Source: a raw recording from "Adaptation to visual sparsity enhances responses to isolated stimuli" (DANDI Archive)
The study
The authors image genetically targeted neurons of the motion-vision pathways in the optic lobe of living, head-fixed Drosophila while the fly views light and dark patterns, and ask whether and how these neurons adapt to stimulus sparsity, that is, whether contrast changes are rare and isolated or dense.

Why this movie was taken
It is one recording of many, across cell types of the ON (brightening) and OFF (darkening) pathways; it was not chosen for what it shows and may be uneventful. L3 lamina neurons, postsynaptic to photoreceptors, express GCaMP6f (+;UASGC6f_+;0595_+; brighter = more calcium) in a 2-7-day-old female. One optic-lobe plane. Top: fluorescence. Bottom: difference from each pixel's median in this clip (grey none, white brighter, black dimmer; ±413 raw units). The clip is one minute (0 to 59.69 s, 195 frames, about 0.31 s apart, 4 raw frames averaged each), starting 4.8 min into 15 min; times assume 13 frames/s, though the file also carries a rate of 3. Background subtracted, smoothed; bleaching uncorrected. Stimulus identity and times are not recorded; scale unknown; orientation may be rotated or mirrored. Speckle is photon noise; paired black and white edges may be motion, faint stripes stray light.

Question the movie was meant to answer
Does calcium in L3 neurons change during visual stimulation, and if so where, when and in which direction?

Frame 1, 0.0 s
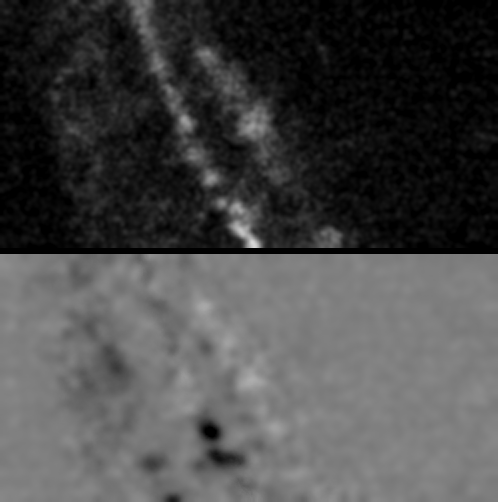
L3 is one of the lamina neurons that take histaminergic input from photoreceptors. Each visual column has one L3, which sends its axon through the chiasm to a terminal in medulla layer M3. Photoreceptors release histamine in light, which hyperpolarizes L3. Other work shows that its terminal calcium therefore falls in light and rises in dark, with a sustained component that tracks luminance and adapts little (PMC8967382). L3 passes this signal to Tm9 and other OFF-pathway cells, and also to Mi9 in the ON pathway (PMC5435463). GCaMP6f will show whether calcium changes as patterns cross the retinotopic array, and whether neighbouring columns change together.

The narrow beaded row is probably the line of M3 terminals. The broader parallel band and the faint diffuse territory on the other side of the row are harder to assign; they could be other labelled parts of L3 or additional cells.

Calcium is already uneven. Two adjacent beads toward one end of the row are about 40% below their own medians and a third about 25% below, while most of the row sits near baseline. The faint territory and the small processes beside the beads are also about 40% or more below, so the low reaches beyond those columns. No matching bright flanks accompany the dark beads, so a local calcium difference fits better than sideways movement. If so, these columns may be viewing light, but the stimulus is unknown. The parallel band is slightly above its median, which later bleaching could also produce.

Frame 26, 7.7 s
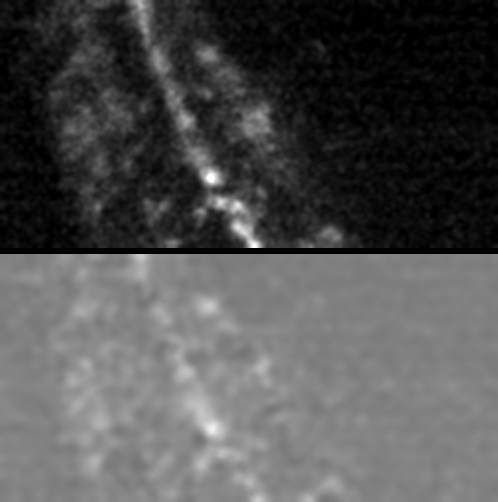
L3 calcium probably stays low along the whole row for the first seven seconds, then steps up within about half a second. By 1.5–3 s the low has spread from the first beads, which remain about 40% below their medians, to the far end (about 35% below) and more weakly to the middle (about 15–20% below). The small processes beside the beads almost vanish. A partial recovery at 4.9–5.2 s brings the beads to within about 15% of their medians before they sink again. From 7.1 s every part of the row brightens together, and by 7.7 s the beads, the stretch before them, the middle and the faint territory are all above median.

Bright light held over many columns would keep histamine release high and L3 hyperpolarized; darkening would then relieve it and admit calcium along the array. L3's sustained luminance signal would suit so long a low, but the stimulus timing is unknown.

The parallel band is slightly above its median throughout the low, so the field does not simply dim. It does brighten for one frame at 7.4 s, however, so a small focal shift may add to the step.

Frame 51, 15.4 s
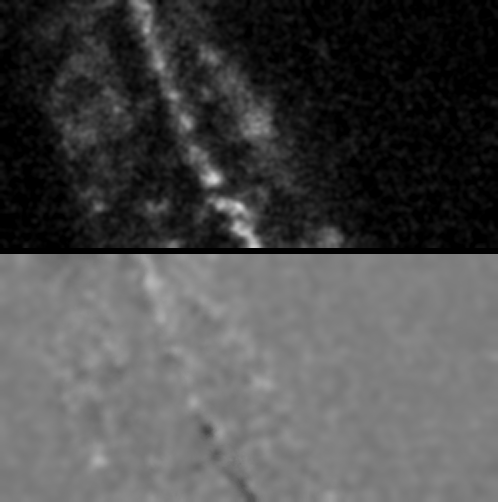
L3 terminals hold a higher calcium level after the step, with brief rises and falls on top of it. The beads that began low now average about 20% above their medians, against almost 40% below during the opening seconds, and even their dips at 10.2–10.5, 12.0, 13.2 and 15.4 s return only to near the median. A lasting loss of light over these columns would shift L3 in this way, with shorter flickers of luminance probably producing the faster swings; with unknown stimulus times this is a guess.

The rises peak near 9.5–9.8, 11.1–11.7, 12.3–12.6 and 14.5 s. Their pattern varies: at 9.5 s the middle of the row and the stretch before the beads lead, at more than 50% above median, whereas at 11.7 and 14.5 s the beads gain most.

The faint territory rises and falls with the row, while the parallel band follows less closely. The far end is mostly below its median from 10.2 to 14.2 s, even while the neighbouring beads are bright, but it joins the 14.5 s rise. At 15.4 s thin dark edges along the beads and far end come with a small sideways shift of the tissue, so that dip is partly movement.

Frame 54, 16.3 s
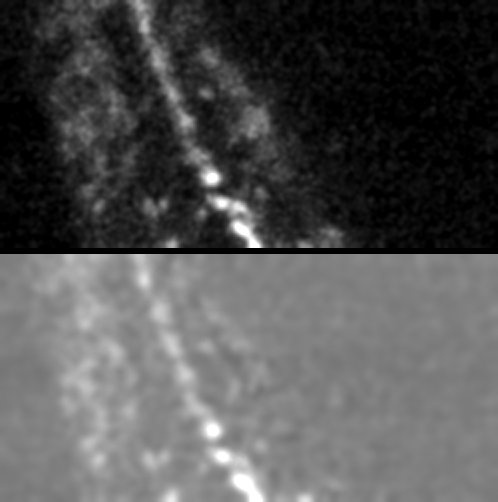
L3 terminals along the whole row probably take up calcium together here. Two beads go above their medians by 15.7 s while the far end still has a dark edge. By 16.0 s the far end, the rest of the row, the small processes beside it and the faint territory have brightened too, and nearly all are brighter still or held at 16.3 s, when most lie between about 25 and 50% above their medians. This climb over about 0.9 s would suit darkening across many columns: less histamine reaches L3, it depolarizes, and voltage-gated calcium channels in its terminals probably open.

The beads that started lowest gain most in absolute brightness, but they also start brighter than the middle of the row. Relative to resting brightness the rise is much more even, so it says little about those columns being driven harder.

The far end's dimness was not lasting. The strongest beads brighten without matching dark flanks, so sideways movement cannot explain most of the rise. The parallel band changes less and unevenly, which argues against a field-wide brightness artefact, but an axial shift could still contribute.

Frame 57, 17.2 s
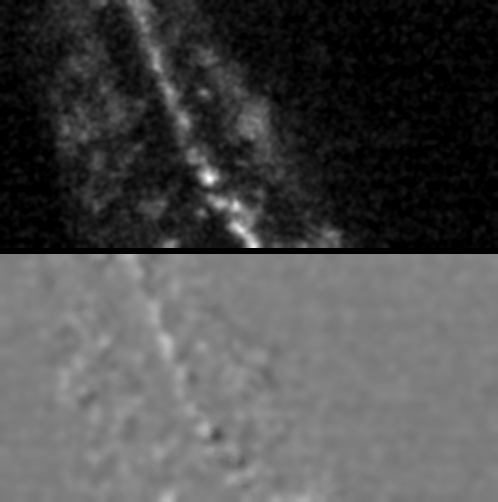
The brief rise in L3 terminals ends almost at once, but calcium probably falls only partway toward the opening low. By 16.6 s the two strongest beads are back near their medians and the faint territory has lost most of its excess, while the middle of the row stays about 20% up. Returning light would increase histamine release, hyperpolarize L3 and close its calcium channels.

Measured from the level held in the first seven seconds, the beads lose about half of their excess in this 0.3 s step. That is within reach of GCaMP6f, whose decay times were near 0.15 s in cardiac cells (PMC4630588), so speed alone does not call for a change of focus. A contribution from axial movement cannot be excluded.

The beads are near or slightly above their medians at 16.9 s. By 17.2 s the lead bead has a bright side and a dark side, and parts of the row show the same pairing, which fits a small sideways shift rather than new calcium entry. The terminals show no further rise, yet remain well above the opening low.

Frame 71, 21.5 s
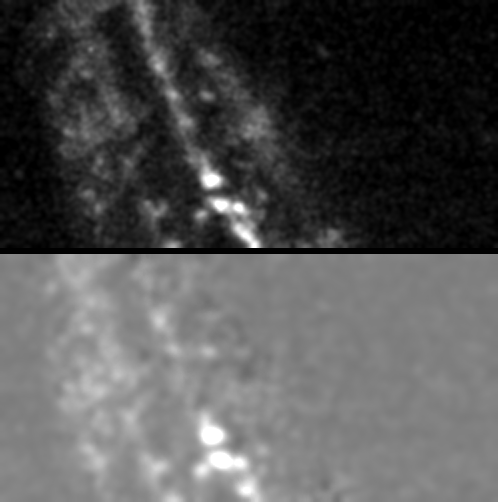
L3 terminals go through three more brief calcium rises, and their pattern along the array changes. At 17.8 s nearly the whole row and the faint territory beside it brighten together, then fade by 18.8 s. At 20.0 s the rise is concentrated in the beads that began the clip low and in the far end. These return close to baseline by 20.9 s, then reach their highest level yet at 21.5 s, with the small processes beside them. The rest of the row gains much less.

A uniform change in brightness would not redistribute the signal this way, so columns are probably driven differently, perhaps by darkening that covers most columns in one case and a smaller patch in the others. Those columns would get less histamine, depolarize and admit calcium. The parallel band stays mixed or slightly low. Tissue movement still contributes: paired edges flank the beads at 20.9 s, and at 21.5 s the row sits slightly shifted while new detail appears in the faint territory, so the size of this peak is uncertain.

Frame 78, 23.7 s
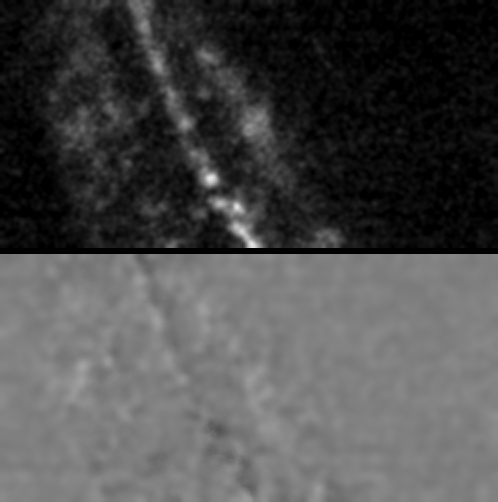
L3 terminals now lower their calcium over about two seconds, a more gradual fall than the abrupt drop after 16.3 s. The beads that peaked at 21.5 s stay well above their medians through 23.1 s, are only mildly raised at 23.4 s, and slip slightly below by 23.7 s. The rest of the row, brighter at 21.8 s, fades too, as do the faint territory and the small processes.

A rise lasting this long strengthens the case for real calcium entry at 21.5 s. Because GCaMP6f usually decays faster, L3 probably stayed partly depolarized before inhibition returned, perhaps as light and histamine release gradually recovered; L3's known sustained response to darkness would fit.

Focus drift remains possible: the parallel band goes from mixed or slightly low to slightly high as the beads fade. By 23.7 s, paired edges along the row show sideways movement, so the final dip below median may not be calcium.

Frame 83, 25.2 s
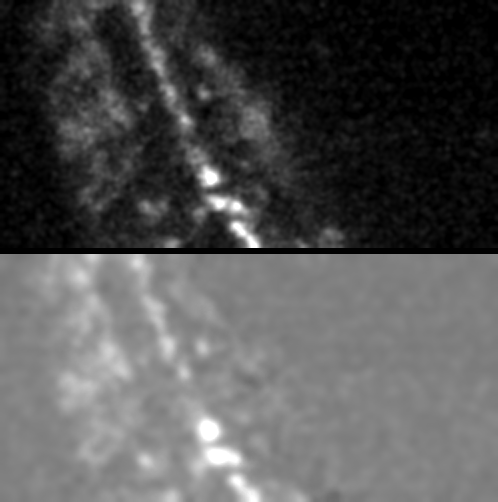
L3 terminals rest near baseline for about a second, then probably take up calcium steeply along the whole array. The beads that began the clip low stay near or slightly below their medians through 24.6 s. They and the faint territory brighten at 24.9 s. By 25.2 s the two strongest beads are about 50–65% above median, and the far end, the stretch before the beads and the middle are each about a third above. The response is therefore shared by every column in view, with roughly a twofold difference in size, which could reflect uneven drive or uneven resting calcium.

A rise over two successive frames suits depolarization as darkening withdraws histamine, although the stimulus is unknown. The strongest beads lack matching dark flanks, so sideways movement cannot account for them, while the parallel band stays mixed, as in earlier rises. The faint territory's repeated pairing with the terminals makes a shared drive more plausible, but small processes again sharpen, so an axial shift may add to the size.

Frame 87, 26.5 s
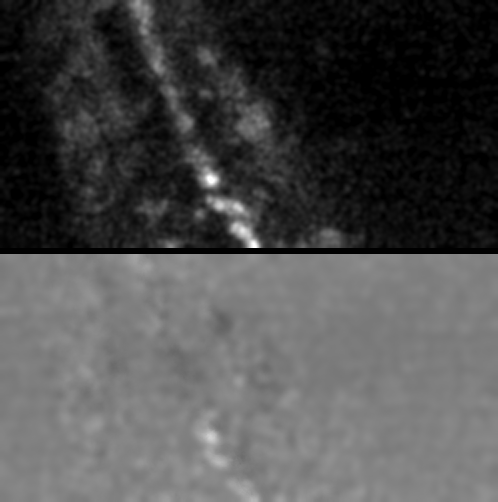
L3 terminals lose part of the 25.2 s rise in one step, then keep a modest excess for about a second, strongest in the columns that began the clip low. By 25.5 s those beads have fallen from about 50–65% to about 25% above median, and the rest of the row is nearly at baseline. Counted from the opening low, that is a loss of about a third of the excess in 0.3 s, which GCaMP6f can follow, so it need not mean that a focal shift inflated the peak.

A partial rebound follows. The beads are still raised at 25.8 s and reach about 35% at 26.2 s, when the rest of the row recovers a little and the faint territory and small processes recover more strongly. All fade by 26.5 s. A weaker darkening that again lowered histamine release could produce this, as could tissue returning toward focus.

At 26.5 s the beads are bright along one side, with faint dimming opposite, so some of their remaining excess is probably sideways movement.

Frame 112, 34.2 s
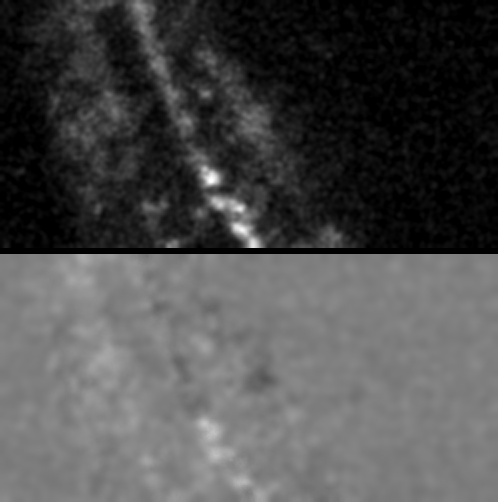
L3 terminals go from a strong calcium peak to an array-wide low within a second, then recover in repeated rises. The beads that began the clip low climb to about 60% above their medians at 28.0 s, with the far end and, more weakly, the rest of the row. They fall step by step through 28.3 and 28.6 s, and by 28.9 s they are about 30% below while the whole row is dim, without matching bright flanks. Brightening across many columns would do this: photoreceptors release more histamine, L3 hyperpolarizes and its calcium channels close while existing calcium is cleared. The parallel band hardly dims, which argues against a field-wide loss of signal.

Recovery is uneven. The faint territory and small processes are already clearly raised at 30.2–30.5 s, while the beads are only near their medians and show some sideways movement, so these parts seem to respond sooner. The beads then rise strongly at 31.1–31.7 s and again at 32.9 and 33.8 s, with a sharp dip at 33.2 s, before easing at 34.2 s. The middle of the row gains little in the last two, so the drive is probably stronger over the bead columns.

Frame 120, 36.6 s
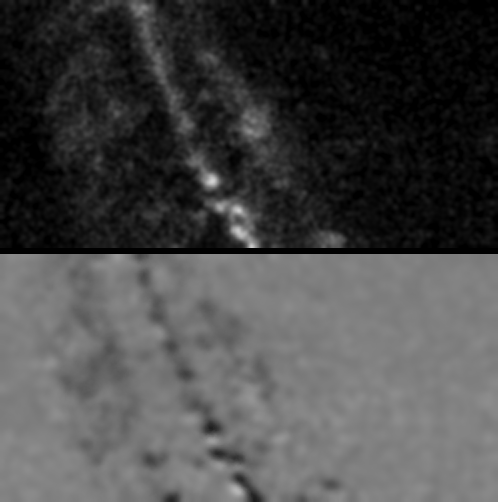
L3 terminals in the columns that began the clip low go through another strong calcium rise and then fall below baseline. Those beads are near their medians at 34.5 s, when the middle of the row dips, hold a small excess to 35.4 s, then climb to about 55–70% above median at 36.0 s. The far end gains about 30%, and the middle less. Darkening over that patch would relieve histaminergic inhibition of L3 there, with stimulus timing unknown.

The beads drop to about 25% above median at 36.3 s and about 20% below at 36.6 s, when the row, the faint territory and the small processes are all low. Falling over successive frames, each removing a third to two-thirds of what remains above the opening low, resembles calcium clearance followed by GCaMP6f, as returning light would cause.

Movement adds to it: bright slivers beside the dark beads at 36.6 s show some displacement, and part of the parallel band dims for that frame too. The depth of the drop is therefore less certain than its direction.

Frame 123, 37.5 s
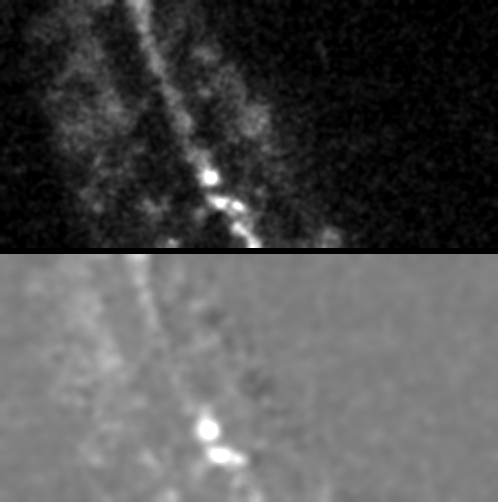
L3 terminals probably go from low calcium to a strong rise within about 0.6 s, largest in the columns that began the clip low. At 36.9 s those beads sink to 30–45% below median and most of the row stays dim, now without clear bright flanks, so calcium itself is low and not only displaced from view. Light-driven histamine release would keep L3 hyperpolarized in this way.

The whole row turns upward in the next frame. The two strongest beads pass their medians at 37.2 s and are about 45–60% above them by 37.5 s, with no matching dark flanks. The middle climbs from about 30% below to its median, and the far end from about 25% below to 10% above, although a dark edge remains there at 37.2 s. The columns thus seem to start together and differ mainly in size, as if one darkening released them all by different amounts; the stimulus is unknown.

The faint territory and small processes make most of their gain in the first step, ahead of the beads, so they may be faster parts of the same response. A focal shift could still enlarge the rise.

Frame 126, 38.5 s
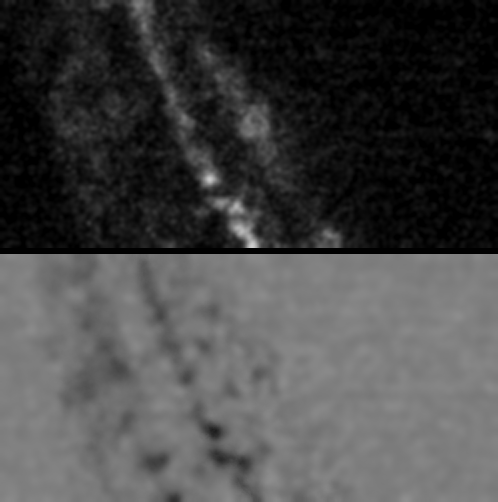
L3 terminals lose the 37.5 s rise over about a second, then probably sink below their usual calcium across the array. The beads that began the clip low are clearly weaker but still raised at 37.8 s, near their medians at 38.2 s and 25–30% below by 38.5 s, whereas the far end is already close to baseline at 37.8 s. This stepwise decline is what GCaMP6f would report if returning light restored histamine release, hyperpolarized L3 and closed its calcium channels while existing calcium was cleared.

The last step is broader: the row, the faint territory and the small processes dim together without clear bright flanks, as at 28.9 s. This suits brightening across many columns better than sideways movement. The faint territory and small processes fall furthest relative to their own brightness, about 40–60%. The parallel band dims only slightly and keeps its outline, which argues against a field-wide loss of signal, although a focal shift away from the faint territory could still add to the drop.

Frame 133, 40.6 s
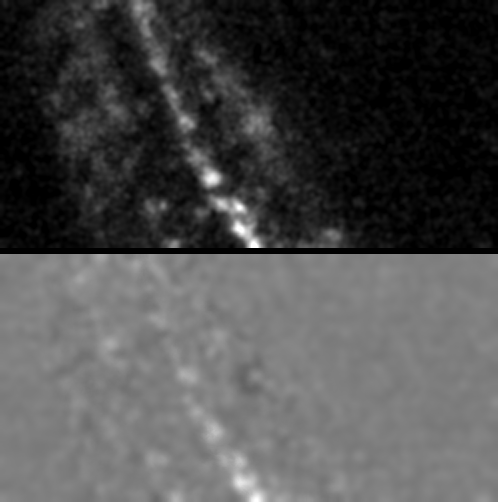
L3 terminals hold their calcium low for about 1.5 s, back at the level of the first seven seconds, then raise it along the whole array within about 0.6 s. The beads that began the clip low darken further by 38.8 s and stay about 40% below median through 40.0 s. The rest of the row and the faint territory are low too, and the small processes nearly vanish again. The swings that marked the preceding half minute stop, as they did at the start. Sustained light would keep histamine release high and L3 hyperpolarized, in keeping with L3's known sustained luminance signal; a held focal shift cannot be excluded, though the parallel band changes little.

The far end begins to creep up from 39.7 s. At 40.3 s the whole row then jumps by a similar fraction, about 20–30% of its median. Because the far end started higher, it is already bright while the neighbouring beads are still slightly dim. By 40.6 s the whole row is raised, most at that end. This suits one darkening shared by all columns, with L3 in the far columns less strongly inhibited beforehand, rather than a wave passing along the array.

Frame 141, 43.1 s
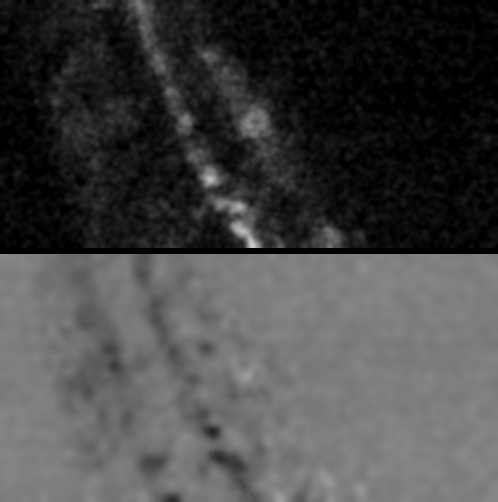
L3 terminals probably keep their calcium modestly raised for about 1.5 s, while the strongest signal passes from the far end to the columns that began the clip low. The far end is still brightest at 40.9 s, about 15% above median; most of the row is mildly raised at 41.5 s; and those beads dominate at 41.8 and 42.2 s, at about 20–35% above, when the far end is back near baseline. Darkening that lingered over one patch while another brightened could redistribute histamine release, and so L3 depolarization, in this way, but stimulus timing is unknown.

The beads are then well below median by 42.8 s, and by 43.1 s the whole row, the faint territory and the small processes are low too. Returning light could hyperpolarize L3 this way. The faint territory is already well down at 42.5 s, when the row has only just slipped below its median, so it again changes ahead of the terminals. A rigid focal shift should move both at once, which makes a real difference in calcium timing more likely, though some axial movement remains possible.

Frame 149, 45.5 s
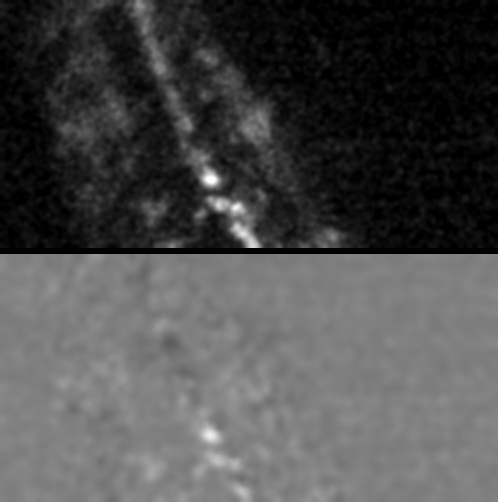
L3 terminals probably recover from low calcium over about a second, rest near baseline for another second, then take it up again in the columns that began the clip low. At 43.4 s the whole row is still about 15% below median, although the faint territory and small processes have made a large part of their recovery. They tend to turn a little sooner than the terminals, on the way up as well as down, so they could be cells or branches with faster calcium that share the same visual drive. Most of the row is back by 44.0 s; the far end is slower, and paired edges there show some sideways movement. Gradual loss of histaminergic inhibition would allow such a return.

At 45.5 s the lead bead rises to about 20% above its median without a matching dark flank; its neighbours and the far end rise less, and part of the middle dips slightly. Local darkening could depolarize L3 in that patch, but the small processes also sharpen, so focus may contribute.

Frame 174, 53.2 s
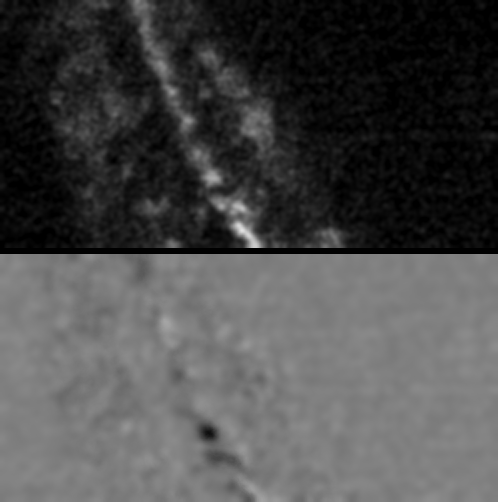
L3 terminals go through several brief calcium swings, and the two ends of the visible array come apart. The row falls from 46.2 s and is lowest at 47.7 s, with the beads that began the clip low 35–45% below median and the far end and middle about 25–30% below. The faint territory is low then as well and recovers first, by 48.0 s. Light-driven histamine release hyperpolarizing L3 would suit this low, which runs the length of the row without a matching bright flank.

The beads then rebound for one frame at 48.3 s, fall at 48.9 s, join a weak row-wide rise at 49.2 s and fall again. From 49.5 s they stay mostly 10–40% below median, whereas the far end holds at or above its own. At 51.4 and 52.0 s the far end rises by about 40–45% and the stretch beside it by 25–30%, while the beads barely exceed baseline; at 53.2 s the lead bead is again low.

Neighbouring columns therefore now carry different calcium, as brighter light over the beads than over the far end would produce. Paired edges at the far end show some movement, and focus may also contribute.

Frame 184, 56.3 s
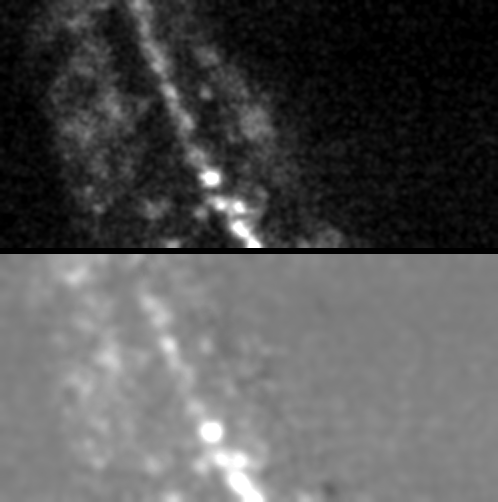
L3 terminals in the columns that began the clip low keep their calcium down for most of this interval, then join a steep rise along the whole array. Those beads are below their medians through 56.0 s, apart from a brief return to near baseline at 54.5 s, when the far end and the stretch before the beads are 25–35% above theirs. That contrast continues the local low seen at 53.2 s, perhaps from brighter light and more histamine over this patch, although a bright stretch beside dark beads at 54.8 s comes with a small sideways shift.

Between 55.7 and 56.3 s the beads climb from about 30% below median to 50% above, without matching dark flanks, and most of the jump comes in the last frame. The far end rises by nearly as much, and the stretch before the beads and the middle by about 40%, so relative to resting brightness this is one of the most even rises of the minute so far. Widespread darkening could relieve histaminergic inhibition and let calcium enter this quickly, though stimulus timing is unknown. One of the small processes is already above median at 56.0 s, ahead of the beads, and the faint territory follows. The parallel band stays mixed, although an axial shift may still enlarge the rise.

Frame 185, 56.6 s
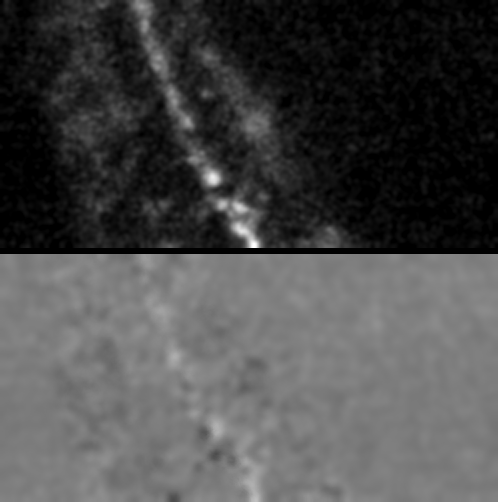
L3 terminals lose about half of their raised calcium signal within about 0.3 s. The columns that began the clip low drop from about 50% above their medians to near baseline, which is still far above the level they held at the start. The far end and the middle stretch keep a small excess, while the faint territory and small processes fall to or below median, again ahead of the row.

Returning light would restore histamine release, hyperpolarize L3 and stop calcium entry while existing calcium is cleared. Because the median is not the floor of the signal, halving in 0.3 s is a fall GCaMP6f can follow, so it is no reason to dismiss the 56.3 s rise.

Movement is present but smaller: the lead bead has a bright side and a dark side, and the weak excess at the far end lies mainly along one edge, so the tissue has shifted slightly sideways. An additional axial shift cannot be excluded.

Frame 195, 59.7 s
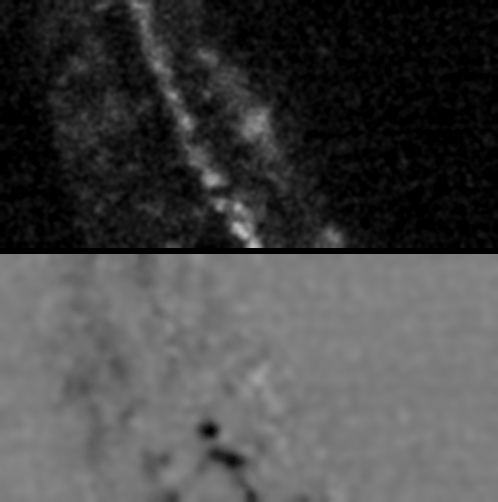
L3 terminals swing from low calcium to an array-wide rise and back, ending low mainly in the columns that began the clip low. Those beads are about 40% below their medians by 57.2 s, when the rest of the row is lower by about 20% and the faint territory and small processes are dim too. At 57.8 s the whole row is raised, the beads, the stretch before them and much of the middle by about 35–45%, without matching dark flanks. Widespread darkening would relieve histaminergic inhibition and depolarize L3 this way.

The faint territory and small processes brighten with that peak and are already back below median at 58.2 s, while the middle of the row is still raised. They thus share the response but leave it sooner, which suits faster calcium better than a single movement of the tissue. By 58.8 s the row is low again. At 59.7 s most columns are near baseline while the beads and far end stay low, as if light and histamine persisted there.

The parallel band follows none of these swings clearly. This minute supports L3 calcium changing in both directions, unevenly across columns, but cannot tie any swing to the stimulus.

